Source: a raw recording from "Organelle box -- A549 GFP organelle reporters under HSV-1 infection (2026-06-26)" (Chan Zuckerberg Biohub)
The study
Live human A549 lung adenocarcinoma cells, each well carrying one GFP-tagged organelle marker, were left uninfected or given mCherry-tagged herpes simplex virus 1 (HSV-1) at MOI 3 and imaged every 3 h. The archive collects many fields per marker and condition; for this marker there are 32 infected fields (wells B6, C6) and 9 uninfected ones (well A6).

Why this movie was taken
It is one infected field of the set, not chosen for what it shows, and may be uneventful. Top left: GFP-tagged CLTA, a marker for clathrin-coated vesicles (maximum projection, which may not span the cells' whole depth). Top right: label-free phase reconstructed from brightfield, one plane. Bottom left: the virus's mCherry, which fills infected cells, one plane. Bottom right: Hoechst (DNA), one plane. Spinning-disk confocal, 0.352 µm per pixel; 7 frames at 0, 3, 6, 9, 12, 15 and 18 h after virus was added. Cells can move, divide or detach unseen between frames. Fluorescence is shown at gamma 0.7 with fixed contrast, so the brightest parts can saturate; bleaching, drift and focus are not corrected.

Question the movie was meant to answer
Do the clathrin marker, cell shape, nuclei and viral mCherry signal change over 18 h after virus is added, and if so when and in which cells?

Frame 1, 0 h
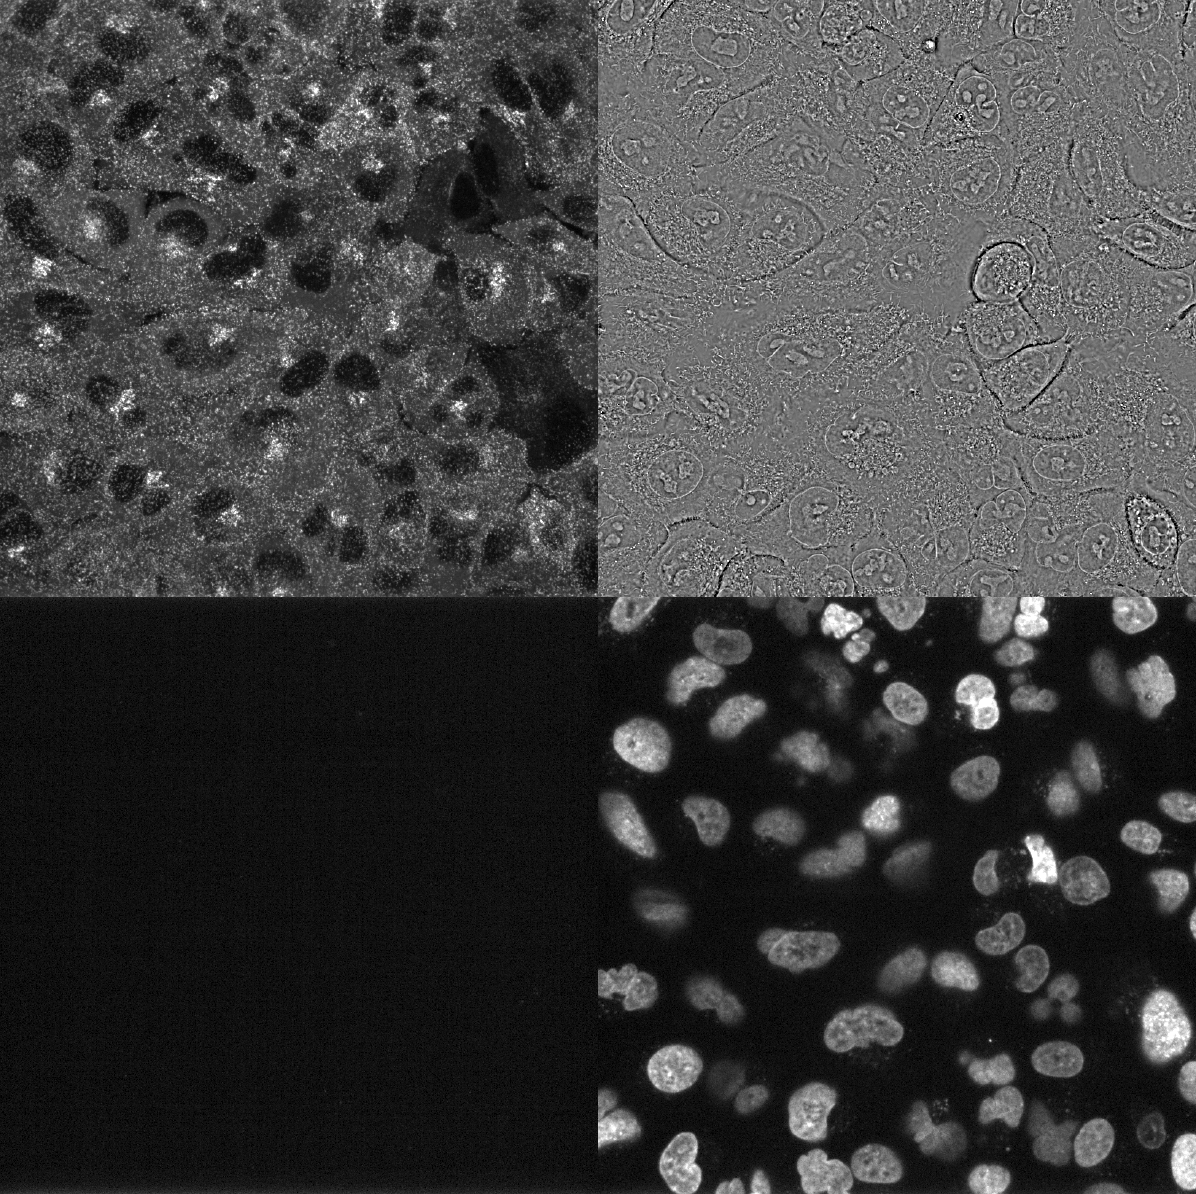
These A549 cells form a nearly confluent epithelial sheet in which clathrin is at work in two places. Clathrin light chain A is part of the coat that bends membrane into vesicles, at the plasma membrane for endocytosis and at the trans-Golgi network and endosomes for sorting cargo. The tagged CLTA fits both: fine puncta dot the cell bodies, probably coated pits and vesicles, and a dense cluster sits beside many nuclei, where the trans-Golgi and recycling endosomes usually lie. The diffuse signal is probably unassembled clathrin. A few cells on one side carry much less CLTA, so tag expression varies before infection can matter.

HSV-1 delivers its DNA to the nucleus, replicates there, and later acquires its envelope from trans-Golgi or endosomal membranes, so the clathrin cluster lies close to the expected assembly route. At MOI 3, about 95% of cells would receive virus if the titre holds for A549.

No cell yet shows mCherry, as expected before viral expression. Most cells are flat, with distinct nucleoli and textured chromatin. Several nuclei are already lobed or fragmented, and a few cells are rounded or have compact, bright DNA; this is baseline abnormality, too early to blame on the virus.

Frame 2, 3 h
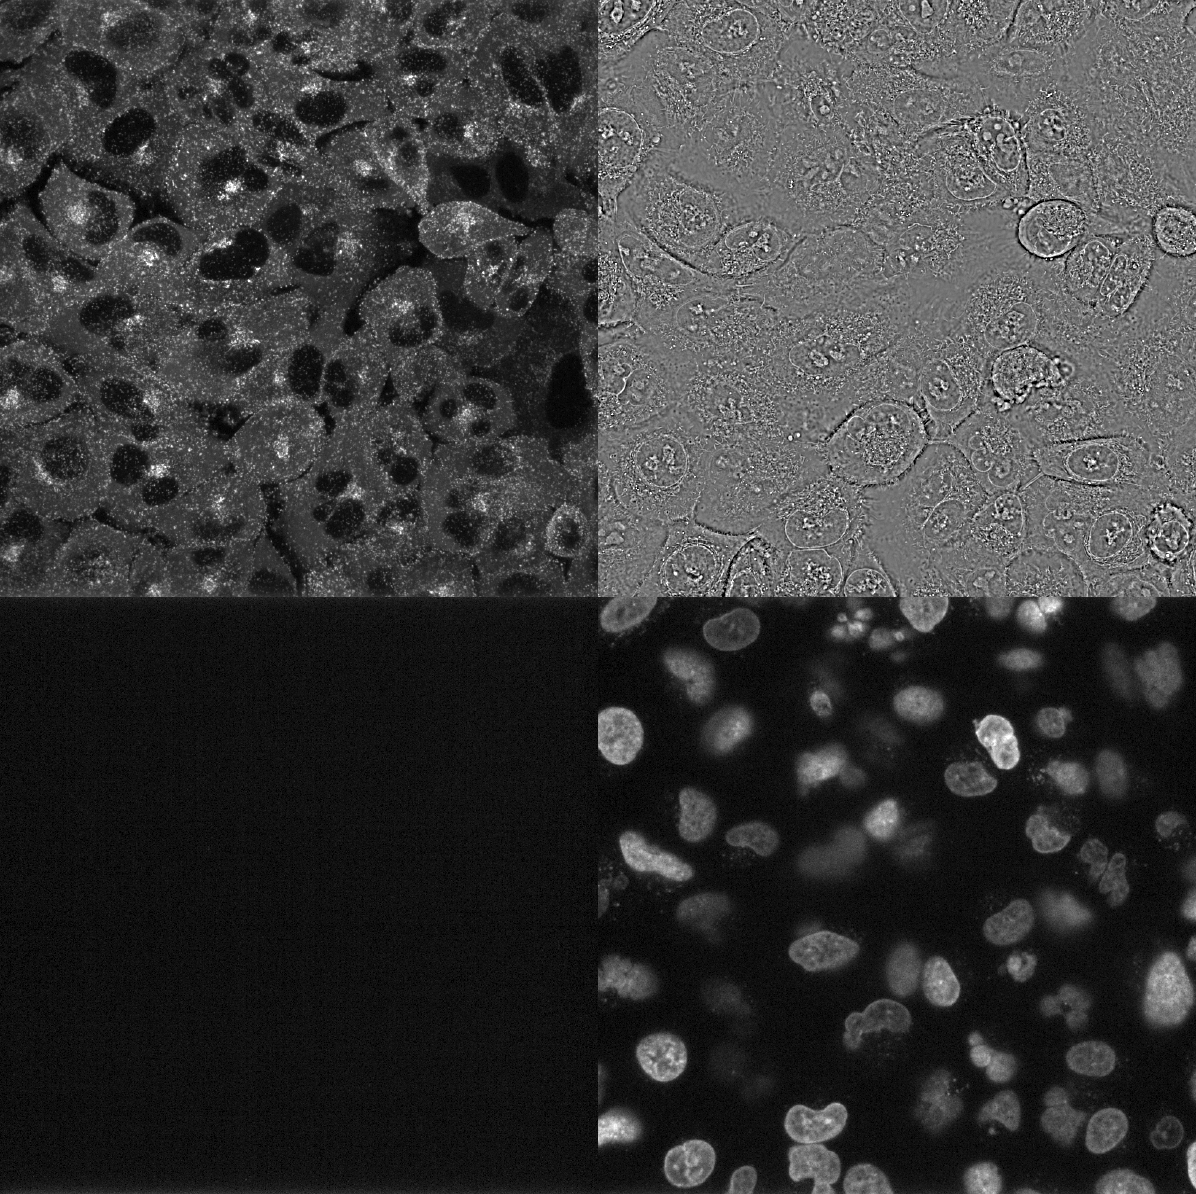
The sheet is loosening before any viral reporter appears. Narrow gaps now separate many cells that were in contact at 0 h, open area rising from about 2% to 6%, and more cells have sharp, contracted borders. Several are rounded, and one has an irregular, blebbed edge. Cells losing adhesion or tightening their actomyosin cortex would look like this. Over the same 3 h the uninfected fields did the opposite: their cells spread and closed gaps, so imaging alone or ordinary migration is an unlikely cause. Those fields began much sparser and saw no inoculum, so crowding or the virus preparation itself, rather than viral gene expression, could still matter.

The clathrin system keeps its layout: CLTA still marks scattered puncta and clusters beside many nuclei, so trans-Golgi and endosomal sorting sites have not broadly dispersed. Some clusters look dimmer, which focus or bleaching could produce.

No cell shows detectable mCherry. Incoming genomes may already be transcribing immediate-early genes, but that is not visible here. Most nuclei keep their shape and chromatin texture, while the lobed and fragmented ones persist; the generally dimmer, blurrier Hoechst is probably partly focus, not DNA loss.

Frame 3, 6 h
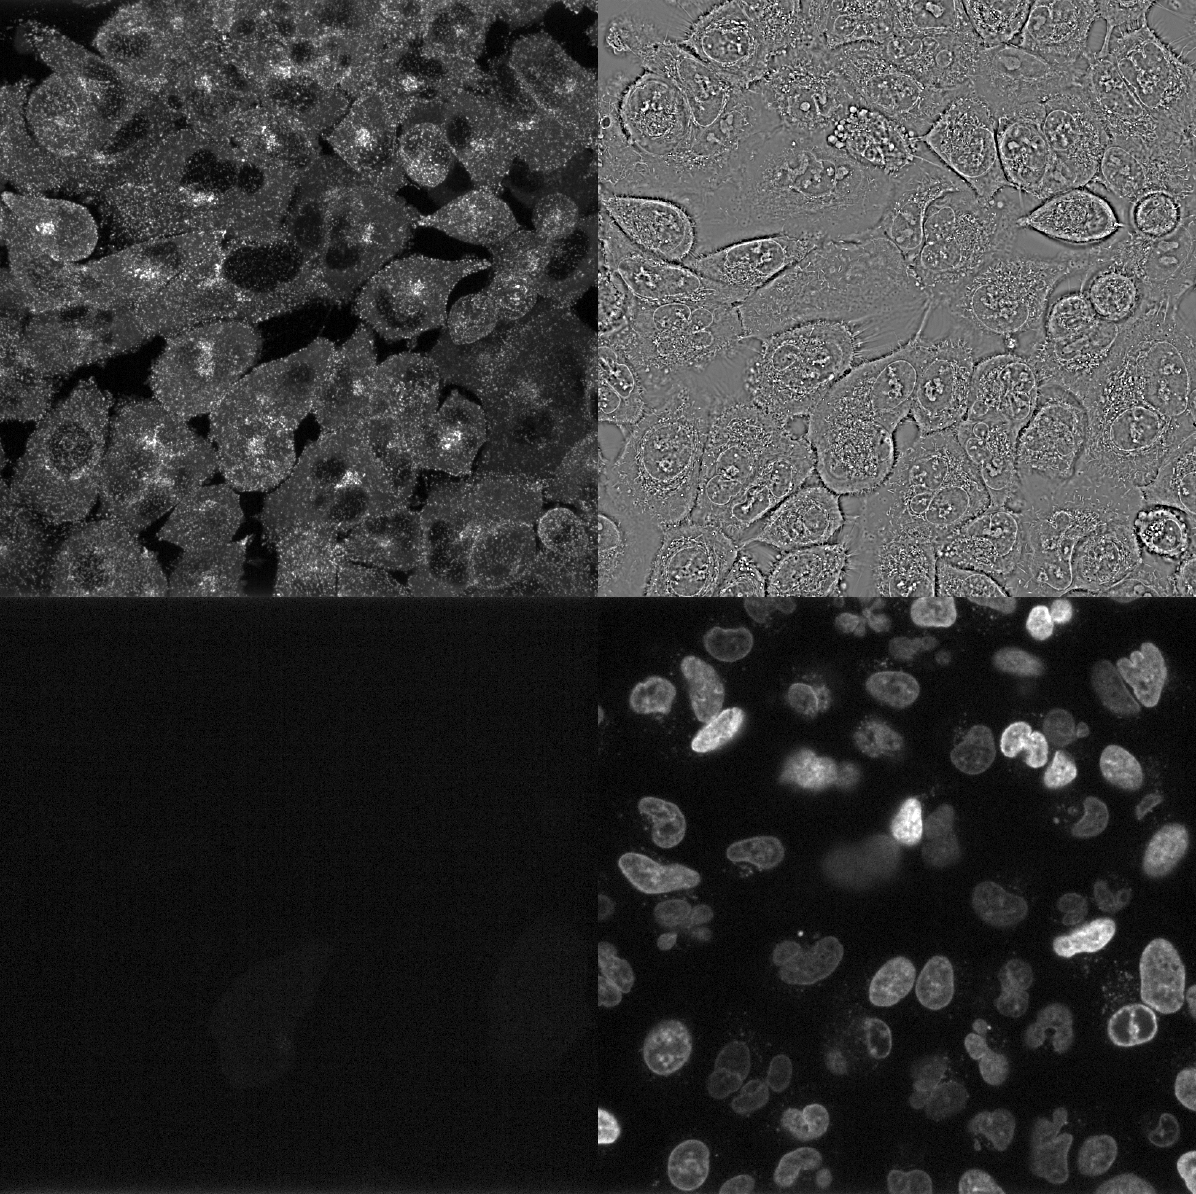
Viral gene expression is now detectable in two cells, probably the leading edge of an unsynchronised infection. Faint mCherry fills one contracted cell with a jagged border and a broad cell low in CLTA. Each appears to contain a nucleus whose Hoechst-stained chromatin is pushed into a rim around a dark interior, crossed by a band in the brighter one. In HSV-1 infection, growing replication compartments displace host chromatin this way, from about 4 h in Vero cells and 7.5 h in B cells (PMC6832731), so these two nuclei are probably already replicating viral DNA. The other cells could still be infected but below reporter detection.

Retraction has spread well beyond the mCherry-positive cells: gaps widen and some cells become tapered or round. Uninfected cells kept spreading and closing their gaps over these hours, so early infection below reporter detection, or the inoculum, is likelier than imaging stress.

CLTA still marks puncta and juxtanuclear clusters. In the contracted mCherry-positive cell, the cluster has loosened into patches around a central core, while a negative neighbour keeps a compact one; this may be early trans-Golgi or endosomal rearrangement, though rounding could cause it too. Sharper Hoechst elsewhere supports a focus effect at 3 h.

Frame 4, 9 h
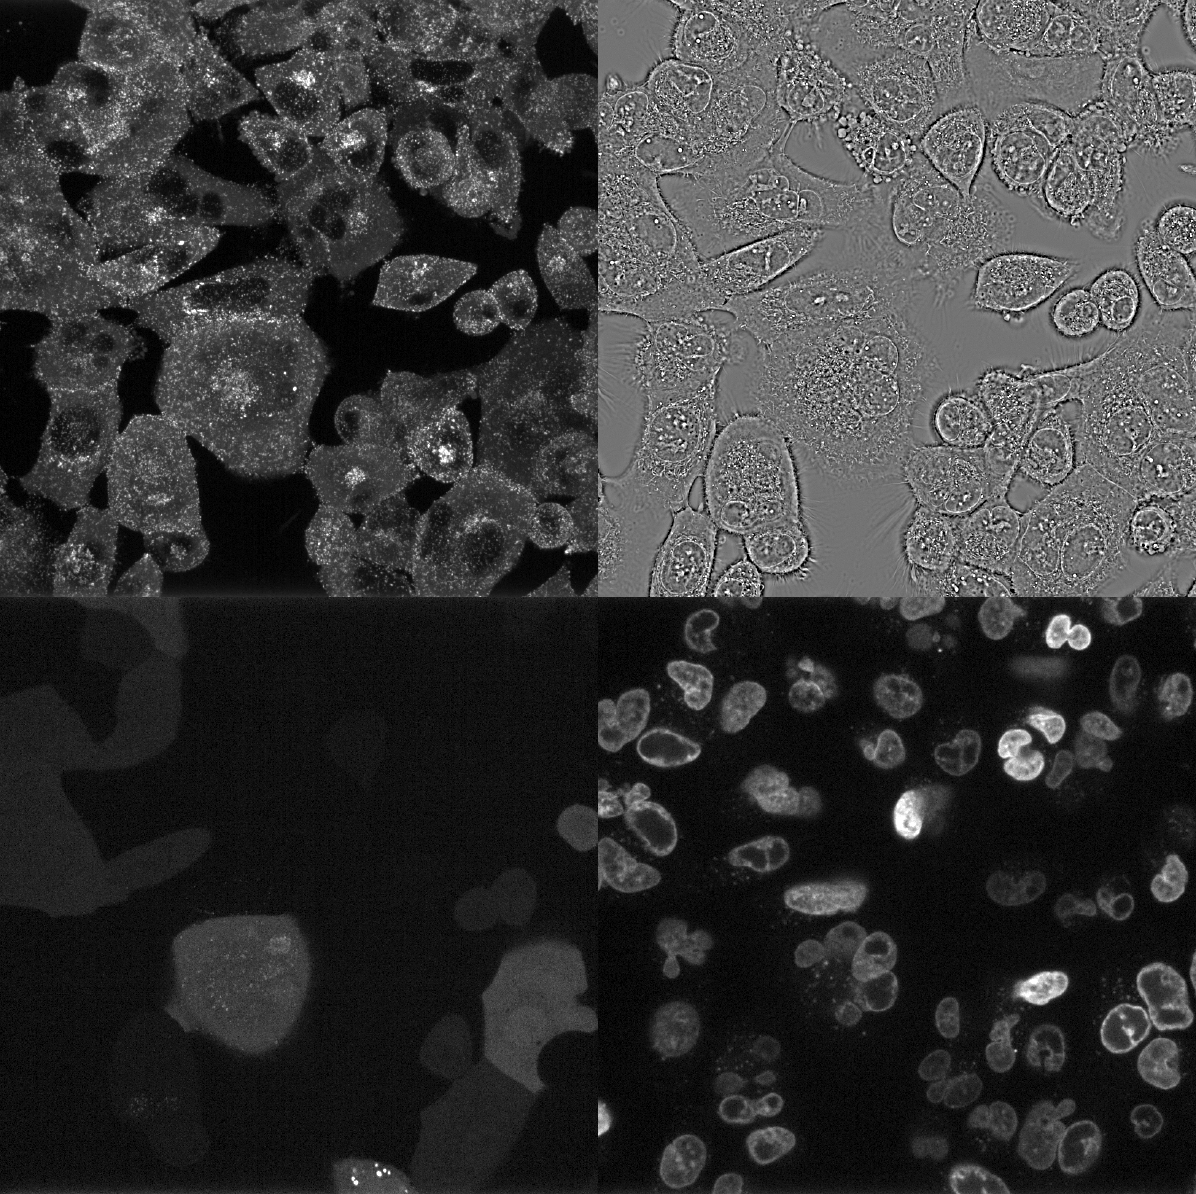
Viral gene expression has spread from two cells at 6 h to at least ten, and nuclear remodelling goes with it. mCherry now fills a group of adjoining cells, a tapered cell, a very broad multinucleate cell and others more weakly. Several nuclei in them that were evenly textured at 6 h now have chromatin pressed into a rim with internal septa, probably because replication compartments have expanded and merged. In the low-CLTA region positive at 6 h, a second nucleus has hollowed beside the first, while an adjacent mCherry-negative nucleus remains filled. This appearance within one interval suits staggered primary infection at MOI 3 better than spread.

The sheet has broken into islands, with about a fifth of the field now bare, whereas uninfected fields are nearly closed. The broad cell shows about five nuclei. It occupies the place of both the contracted positive cell and the negative neighbour above it, whose dim lobed nucleus is no longer seen in a separate cell; fusion of the two is therefore likelier than simple respreading, though 3 h steps cannot prove it.

CLTA still marks puncta everywhere. Compact juxtanuclear clusters persist in several negative cells, whereas the broad positive cell holds one wide, loose central field of puncta. As this cell is spread flat, rounding alone does not explain the loosening; pooling of two cells' trans-Golgi and endosomal membranes might.

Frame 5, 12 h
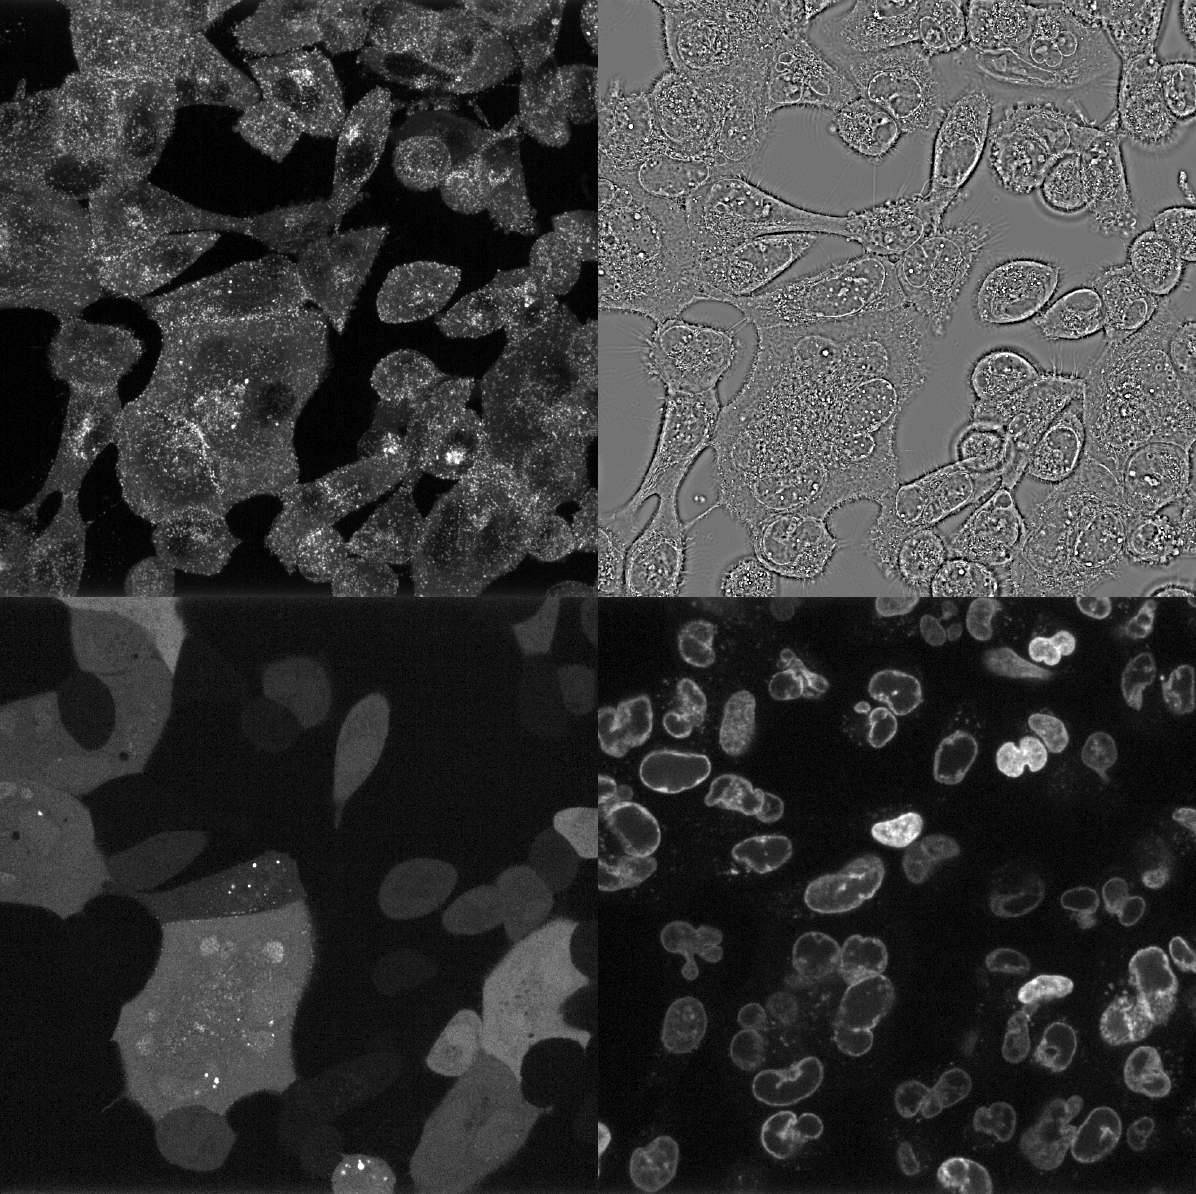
Viral expression is accelerating, and at least one group of cells has probably fused. mCherry has brightened in nearly every cell positive at 9 h and now appears in additional tapered and rounded cells. More nuclei have chromatin pressed into a rim, including an elongated one still filled at 9 h, so replication compartments are probably expanding in later-starting cells too. Some bright, compact nuclei remain filled.

The broad multinucleate cell now shares even mCherry with the area of its much dimmer neighbour below, and the evenly labelled area has about doubled, from roughly 1,900 to 3,800 µm², as expected if viral glycoproteins fused their membranes and cytoplasm mixed. A line of CLTA puncta still marks the old border, so overlap remains possible. Most other touching cells keep distinct mCherry levels: a rounded cell on its lower edge stays much dimmer, and mCherry steps up about threefold across the border with the cell above, so fusion is not general. Granular mCherry patches over some of its nuclei suggest nuclear accumulation of the reporter; the brighter cytoplasmic specks are unidentified.

In this broad cell, CLTA forms a wide, loose central field bounded by that border line, while a few dim or negative cells keep compact clusters. Puncta persist throughout, so clathrin assembly has not broadly collapsed.

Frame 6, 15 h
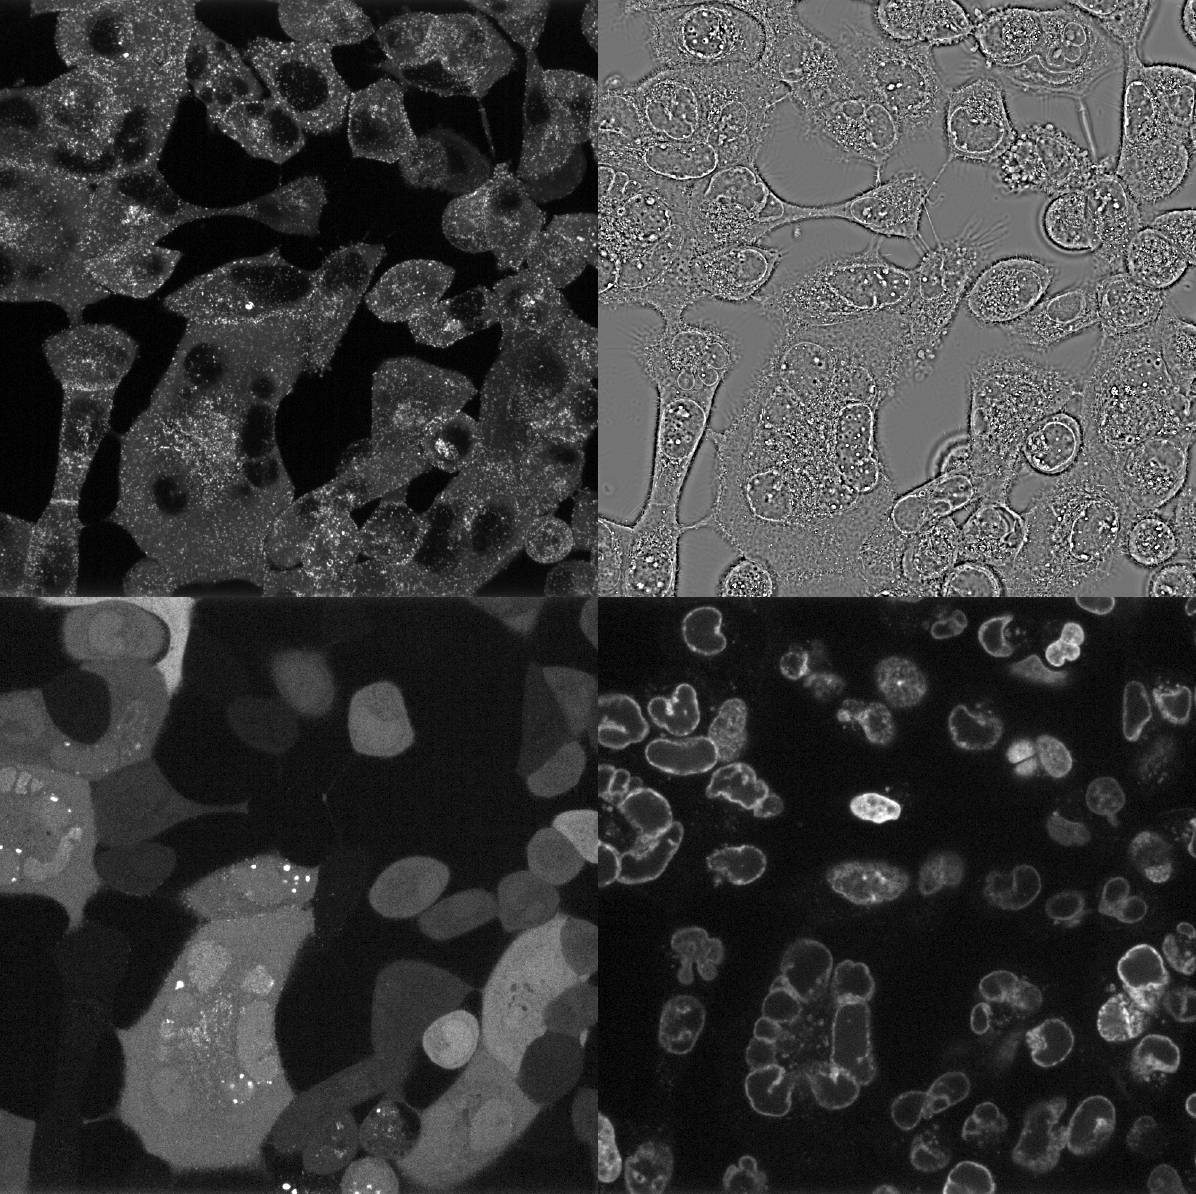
The syncytium has enlarged again and is reorganising. The rounded, dimmer cell on its lower edge at 12 h is no longer separate: uniform mCherry covers its place, and a nucleus with an inward chromatin fold, probably its own, has joined the ring, so it has probably fused too. The line of CLTA puncta that crossed the broad cell is also gone, and its loose CLTA field has extended across the old border into one continuous field, ringed by roughly ten nuclei, most now hollowed. Microtubule motors gathering nuclei and Golgi membranes could produce this, but nothing here reports them. The cell above keeps a CLTA-marked border, but its mCherry has risen about threefold to near four-fifths of the syncytium's cytoplasm. Independent expression would explain that; early cytoplasmic leakage is not excluded.

Viral expression continues to climb in previously dim cells, and mCherry now exceeds cytoplasmic levels in more nuclei of both large multinucleate cells, supporting nuclear accumulation of the reporter. A few tapered cells remain nearly negative.

One rounded, strongly mCherry-positive cell still has a compact juxtanuclear CLTA cluster, so infection does not always scatter it. Puncta persist; the sharper nuclear voids in CLTA may reflect sampled depth.

